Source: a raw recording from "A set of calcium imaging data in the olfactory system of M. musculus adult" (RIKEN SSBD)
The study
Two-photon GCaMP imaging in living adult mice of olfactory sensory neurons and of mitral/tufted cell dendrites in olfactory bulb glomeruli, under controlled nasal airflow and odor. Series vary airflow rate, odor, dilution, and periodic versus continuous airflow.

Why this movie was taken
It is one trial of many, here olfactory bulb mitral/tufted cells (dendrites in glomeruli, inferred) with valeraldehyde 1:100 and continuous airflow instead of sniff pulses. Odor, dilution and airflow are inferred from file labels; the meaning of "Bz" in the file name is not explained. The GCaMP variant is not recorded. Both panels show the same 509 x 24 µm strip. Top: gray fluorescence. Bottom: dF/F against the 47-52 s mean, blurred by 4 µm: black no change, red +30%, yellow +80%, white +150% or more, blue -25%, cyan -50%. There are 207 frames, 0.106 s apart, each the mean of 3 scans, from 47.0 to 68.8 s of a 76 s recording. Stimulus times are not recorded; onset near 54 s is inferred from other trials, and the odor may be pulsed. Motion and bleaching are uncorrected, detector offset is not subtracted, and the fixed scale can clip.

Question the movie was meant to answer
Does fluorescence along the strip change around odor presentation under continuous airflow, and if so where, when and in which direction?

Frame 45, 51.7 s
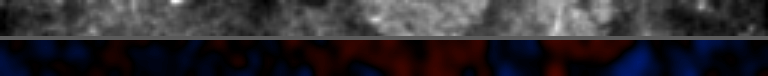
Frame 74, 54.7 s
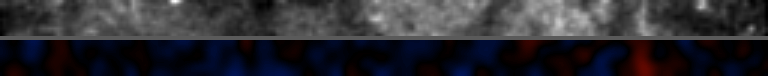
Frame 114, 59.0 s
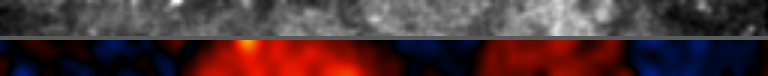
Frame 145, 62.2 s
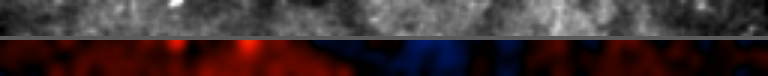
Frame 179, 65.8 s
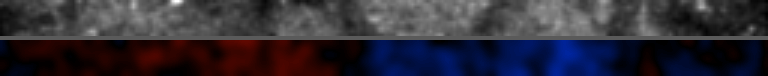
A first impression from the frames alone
Four neighbouring domains show four temporal modes to one presumed stimulus: pulsed, single-shot, sustained and not excited. Within about 400 µm, the two-lobed tufts fire ten transients from about 55.1 s. The outer glomerulus fires once (peak 55.4 s). The bright glomerulus holds a modest elevation of 10-24%. The central one is not excited. Onsets are staggered over about 0.2 s (two-lobed, then outer, then bright). The outer glomerulus peaks in the trough between the first two transients of its neighbour, and the bright glomerulus's small ripple is lowest when the two-lobed stretch peaks. If odor pulses drove every domain with the same delay, the ripple should be in phase, so receptor-specific delay and adaptation or inhibition between glomeruli is needed. The sequence is seen in the frames; the cause is inferred.

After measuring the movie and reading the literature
Neighbouring smell-processing glomeruli follow different time courses
In one recording from one mouse, during what was probably a train of odor pulses, neighbouring smell-processing areas of the brain behaved differently: one stretch answered all ten pulses, one answered strongly only at the start, one stayed mildly raised, and one was not excited; diversity of this kind is largely known.

The limits come first: this is one trial in one animal, with no repeat, clean-air control, valve or breathing trace, or sensory-axon signal. The cause is therefore untested.

Within that trial, four neighbouring domains do follow four time courses. The two-lobed stretch fires ten of ten transients at a period of 0.603 s, nearly clock-like. Its lobes move together (r=0.996). Regular spacing and an abrupt end suggest odor pulses, but that is inference. The adjoining outer domain gives one large event of +113%, at frame 80, in four of four sub-regions. After its decay no frame in the train exceeds 11%. Small 3-9% bumps remain, in phase with the dim far-right field, so perhaps diffuse. The bright domain holds a mean 13.5% elevation. The central domain is not excited. Its early dip averages -12%, below all 71 overlapping pre-stimulus windows, yet single frames are only 2-3 SD and later dips are as deep, so suppression is not firm.

Onsets run frame 77, 78, 79 in both panels, with the bright domain at 80 under a stricter threshold. One stated detail is wrong: the outer domain peaks while its neighbour is still at +44%, two frames before the trough. The opposed bright ripple is supported: r=-0.64 against at most 0.41 in null windows, and a minimum near the neighbour's peak in eight of eight later cycles. In-plane motion, repeated frames, clipping, equal detector sag and three-scan averaging do not explain the main patterns; focus change is not excluded.

What the ripple means is open. At one pulse rate a 0.3 s delay and an inversion look alike, and both fit. Two measurements go weakly against inhibition by the neighbour: no dip at its first peak, and no covariation of size (r=0.03, eight cycles). The first reader is right that identical kinetics and delay cannot account for this strip. That receptor-specific delay or inhibition between glomeruli is required is not shown.

The kind of result is known. The nearest paper opened, Storace and Cohen 2021, found mitral/tufted glomeruli that respond first and are then suppressed, and others suppressed throughout, beside ordinary responders. Glomerulus-specific latencies spread over about 150 ms, and early glomeruli can suppress output cells of later ones. What remains new is narrow: loss within one 0.6 s cycle beside a neighbour following all ten, seen once. The source paper could not be found or read, so whether it plots this is unknown.

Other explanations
1. Bright ripple: delayed excitation (about 55%) against inhibition by the active neighbour (about 30%), other (about 15%). Low-pass plus 0.2 s delay gives ripple r up to 0.69 and whole-trace r up to 0.89; plateau minus 0.10 x two-lobed gives R2=0.82, so both fit. Low-pass without delay fails the ripple (r -0.42 to 0.08). No first-peak dip and no size covariation count against inhibition, but weakly: there was no plateau to inhibit yet, and n=8 with a narrow amplitude range. Half a period is 0.30 s, so one pulse rate cannot separate the two.

2. Outer single shot: receptor adaptation or depolarisation block (about 40%), inhibition recruited by the first pulse (about 40%), onset transient in flow or concentration (about 20%). The neighbour's first response is only about 1.1-1.5 times its later ones, while the outer falls more than tenfold; a steep threshold could amplify a small difference.

3. Detector, in-plane motion or other artefact for the main modes: under 5%. Diffuse light or shared neuropil likely explains the small later outer and dim-field ripples.

4. Breathing, ventilation or an endogenous rhythm rather than odor pulses: about 20%; no airflow trace exists.

5. Central suppression: possible. The early dip is below all pre-stimulus windows, and the dim field and the 425 µm line dip at the same time, which also fits a shared optical or focus change; later spontaneous dips are as deep.

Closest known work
NEAREST OPENED: PMC8474650 Storace & Cohen 2021. Same: mouse mitral/tufted glomeruli under two-photon imaging, repeated odor. 438/500 measurements respond ON; 62/500 are more complex, including 18 that rise to the first presentation then are suppressed on repeats and 9 suppressed, each in trials with an ON glomerulus. Output adapts more than input. Left as new: loss of the response within one 0.6 s cycle beside a neighbour that follows all ten, and a third domain's opposed ripple, in one trial.

PMC6397951 (opened passages). Same: onset latency belongs to the glomerulus, spread about 150 ms. Differs: juxtaglomerular cells, no pulse train.

PMC6597857 Short & Wachowiak 2019 (opened passages). Same: varied mitral/tufted latency, duration and suppression under artificial inhalation. Differs: 0.25 Hz inhalations.

PMC12236928 preprint (opened passages). Same: early-activated glomeruli suppress output cells of later ones. Differs: awake sniffing, optogenetics.

PMC8127944 (opened passages). Same: mitral/tufted glomeruli follow odor fluctuations to different degrees. Differs: widefield, awake, plumes.

Not opened: Economo et al. 2016 (PMC6474342; cited), two-photon suppression of glomeruli; Spors et al. 2006 (PMC6674558, not in the open collection), receptor-input timing.

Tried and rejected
In-plane motion (a shift control was recovered; a check failed on a software argument). Repeated frames. Palette clipping: 0.3% of frame-80 pixels. Equal additive detector sag. Chance locking against pre, post and off-frequency windows: rejected for bright, outer residue and dim field; marginal for central and the 425 µm line. In-window circular shifts reach -0.70, as expected for a periodic signal, so they are not a useful null. Undelayed low-pass of the neighbour for the bright ripple. 'Outer peaks in the neighbour's trough'. Covariation of bright ripple with neighbour amplitude: none, r=0.03, n=8.

PROCESSING: averaging 3 scans gives 5.7 frames per pulse, so the train is resolved, but delays under about 0.1 s are not, and the gap between onsets is one frame each. A 4 µm blur cannot carry signal across 400 µm but softens borders. The strip cuts each glomerulus at one depth, so focus shift or out-of-focus neuropil could give small ripples, not the +113% event. The 47-68.8 s excerpt holds the whole train; baseline choice cannot create its timing.

